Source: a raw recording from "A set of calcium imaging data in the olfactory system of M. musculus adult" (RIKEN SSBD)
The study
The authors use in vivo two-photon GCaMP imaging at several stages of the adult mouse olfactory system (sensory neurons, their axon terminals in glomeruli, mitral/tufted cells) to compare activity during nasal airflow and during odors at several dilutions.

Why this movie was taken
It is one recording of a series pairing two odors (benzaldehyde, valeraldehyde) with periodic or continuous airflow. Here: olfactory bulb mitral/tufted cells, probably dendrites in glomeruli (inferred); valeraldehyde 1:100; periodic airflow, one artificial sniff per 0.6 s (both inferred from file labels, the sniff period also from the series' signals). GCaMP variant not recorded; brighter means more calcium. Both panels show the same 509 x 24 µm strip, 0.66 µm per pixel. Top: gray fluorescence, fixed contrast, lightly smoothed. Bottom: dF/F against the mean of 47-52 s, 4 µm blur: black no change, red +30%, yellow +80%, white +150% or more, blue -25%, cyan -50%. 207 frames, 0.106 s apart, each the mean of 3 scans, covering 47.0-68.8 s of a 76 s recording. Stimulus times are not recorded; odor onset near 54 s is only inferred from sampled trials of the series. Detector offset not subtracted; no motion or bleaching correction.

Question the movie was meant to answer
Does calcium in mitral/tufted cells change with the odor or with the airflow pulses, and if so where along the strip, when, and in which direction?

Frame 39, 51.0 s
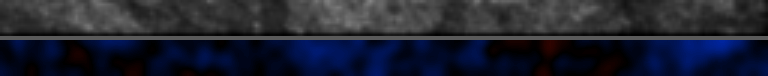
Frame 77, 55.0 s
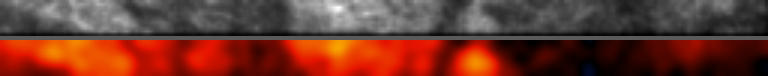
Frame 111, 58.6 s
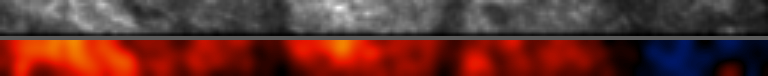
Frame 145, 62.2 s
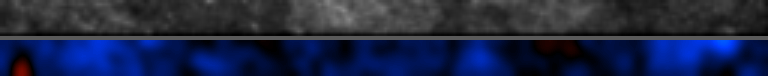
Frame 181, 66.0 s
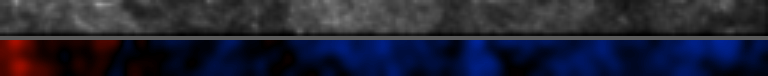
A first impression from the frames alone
Two touching territories swap roles: one responds at odor onset, the other late and at odor offset. Seen: at 55.0 s the compact patch is strongly raised while the neuropil beside it is near its mean. By 55.7 s that neuropil has joined. At 61.3 s the pattern is reversed: the neuropil is well above its mean and the patch below it, along a similar boundary. The neuropil also surges after the odor bursts stop. Inference: two glomeruli with opposite temporal tuning, the second perhaps held back by the first and released when it falls silent, or receiving slow or lingering receptor drive. Because they touch, out-of-focus light could add to the weak inverse pulsing, but it cannot by itself make the offset rise while the patch is low.

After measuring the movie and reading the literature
Neighbouring smell units: one early, one late
In one mouse's smell centre, in both of two recordings with the same smell, two touching patches of nerve-cell branches responded at different times, one at once and the other about 0.8 second later and for over a second after the smell bursts stopped; the cause was not tested, and the pattern fits known variety in timing.

What is missing comes first: no receptor input, odor trace, silencing or second animal is available, so the cause is untested. What is seen is one pair of territories in one field.

A compact patch, P, touches a broader neuropil, N. In 2 of 2 valeraldehyde trials P responds at odor onset while N is near baseline, and after the odor N is raised while P is at or below baseline. At 54.8 s P was at +197% and N at +9%; at 61.3 s, -7% and +63%. N crossed threshold 0.84 and 0.74 s after P. The boundary is the same at both times. Drift, saturation, spill and detector offset do not explain it, and neither averaging nor blur could give adjoining areas opposite states.

The description is too strong in two ways. N is active throughout the odor. The offset surge is modest, 0.32 to 0.50 and 0.48 to 0.57, below N's earlier peaks. With benzaldehyde it is weak in 2 of 2 periodic trials and not convincing in 2 of 2 continuous ones.

N also pulses inversely to P, in 28 of 28 periodic odor cycles over four trials. That looks like inhibition, but most further tests went against P as its source. Averaged over each sniff, N and P rise and fall together in 6 of 6 movies. In valeraldehyde another neighbour, C, predicts the dips better than P. In continuous flow the relation is gone (8 of 14 cycles). Broad inhibition by all early glomeruli fares poorly too: with benzaldehyde N moves with C, not against it, in all 14 cycles, and it follows P by about 0.2 s, as late excitation would.

Two measurements speak against my own preferred reading, slow and lasting drive to N. The 0.2 s lag does not fit valeraldehyde, and N's troughs seem to end with the bursts. In addition, the short benzaldehyde delay lengthens under a 20% spill correction if a fixed threshold is used, though not by half-maximum. I still favor slow drive (about 60%), since C shows sniff-locked transients for about 1.4 s after the bursts, as lingering odor would.

The nearest paper I opened reports slow and outlasting glutamate input to mitral/tufted dendrites, by glomerulus and odor (PMC8059884). OFF responses in glomerular regions are known but rare (PMC3578271). What is left as new is small: this touching pair, and an odor-dependent change in N's airflow phase. The likely source, Iwata et al. 2017, could not be read; 'partly' is a guess from its title and the file name.

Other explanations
1. P specifically inhibits N and releases it (about 5%). For: N against P in 28 of 28 periodic odor cycles. Against: per-cycle N and P rise and fall together in 6 of 6 movies (r 0.80-0.93); adding P to C and E explains little in valeraldehyde (R2 0.55 to 0.59; 0.74 to 0.75; a joint fit that also reweights C and E), and C alone fits better than P alone (0.55 vs 0.48; 0.74 vs 0.43). In fairness, shared adaptation could hide slow inhibition, and P adds 0.10-0.12 in benzaldehyde, with a positive weight.
2. Broad sniff-locked inhibition from early glomeruli, on top of drive (about 17%). For: N's phase inverts only with odor in valeraldehyde. Against: in benzaldehyde N moves with C (0 of 14 cycles against) and with the bright left region L (r +0.54, +0.60); a late-phase excitation looks the same at 9.5 frames/s.
3. P and N belong to one glomerulus with diverse sister cells (about 15%). For: the two gaps are about 110 µm apart, about C's width. Against: sharp boundary, different odor timing.
4. Spill, motion or electronics (about 3%). Spill would add P's pulses with the same sign; N rises while P is low.

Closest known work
Nearest opened: PMC8059884 (passages). Glutamate onto mitral/tufted dendrites shows transient, tonic, slow 'facilitating' and prolonged-after-offset patterns by glomerulus and odor; calcium and glutamate are highly correlated, with little evidence for lateral inhibition. Same: slow rise, outlasting. Left as new: the touching pair and the odor-dependent change of airflow phase in N, of unknown cause.
PMC3578271 (passages): OFF responses in 2% of 91 responding glomerular regions; N is ON plus outlasting, not pure OFF.
PMC12236928, preprint (passages): early glomeruli suppress mitral/tufted cells of later ones, faster and broadly.
PMC8578712 (passages): distinct glutamate time courses persist after APV+NBQX, though some change; suppressive calcium responses were eliminated.
PMC6597857 (passages): inhalation-linked diversity; suppression rare.
Not opened, abstracts only: PMC6367436 (lateral inhibition scarce, unorganized); PMC6265328 (functionally mixed glomeruli rare in OMP+/- mice).

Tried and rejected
Motion, saturation, spill subtraction, a farther N region at 555-600 and detector offset do not remove the valeraldehyde effect. A slow P-N trade-off was sought and the opposite found, r +0.80 to +0.93 in 6 of 6. P as the particular source of the dips is not supported. My first report named broad early inhibition at 0.3; the benzaldehyde counts against C and the lag test lowered it. The post-odor return to normal phase rests on two cycles and is only suggestive.
Could display or processing make it? The strip is one plane, not a projection; three-scan averaging and 8-bit display limit phase to about a tenth of a second but cannot give two adjoining areas opposite states. Blur mixes a few µm at the border, while the far N region gives the same result. The excerpt (47-68.8 s) omits later recovery.

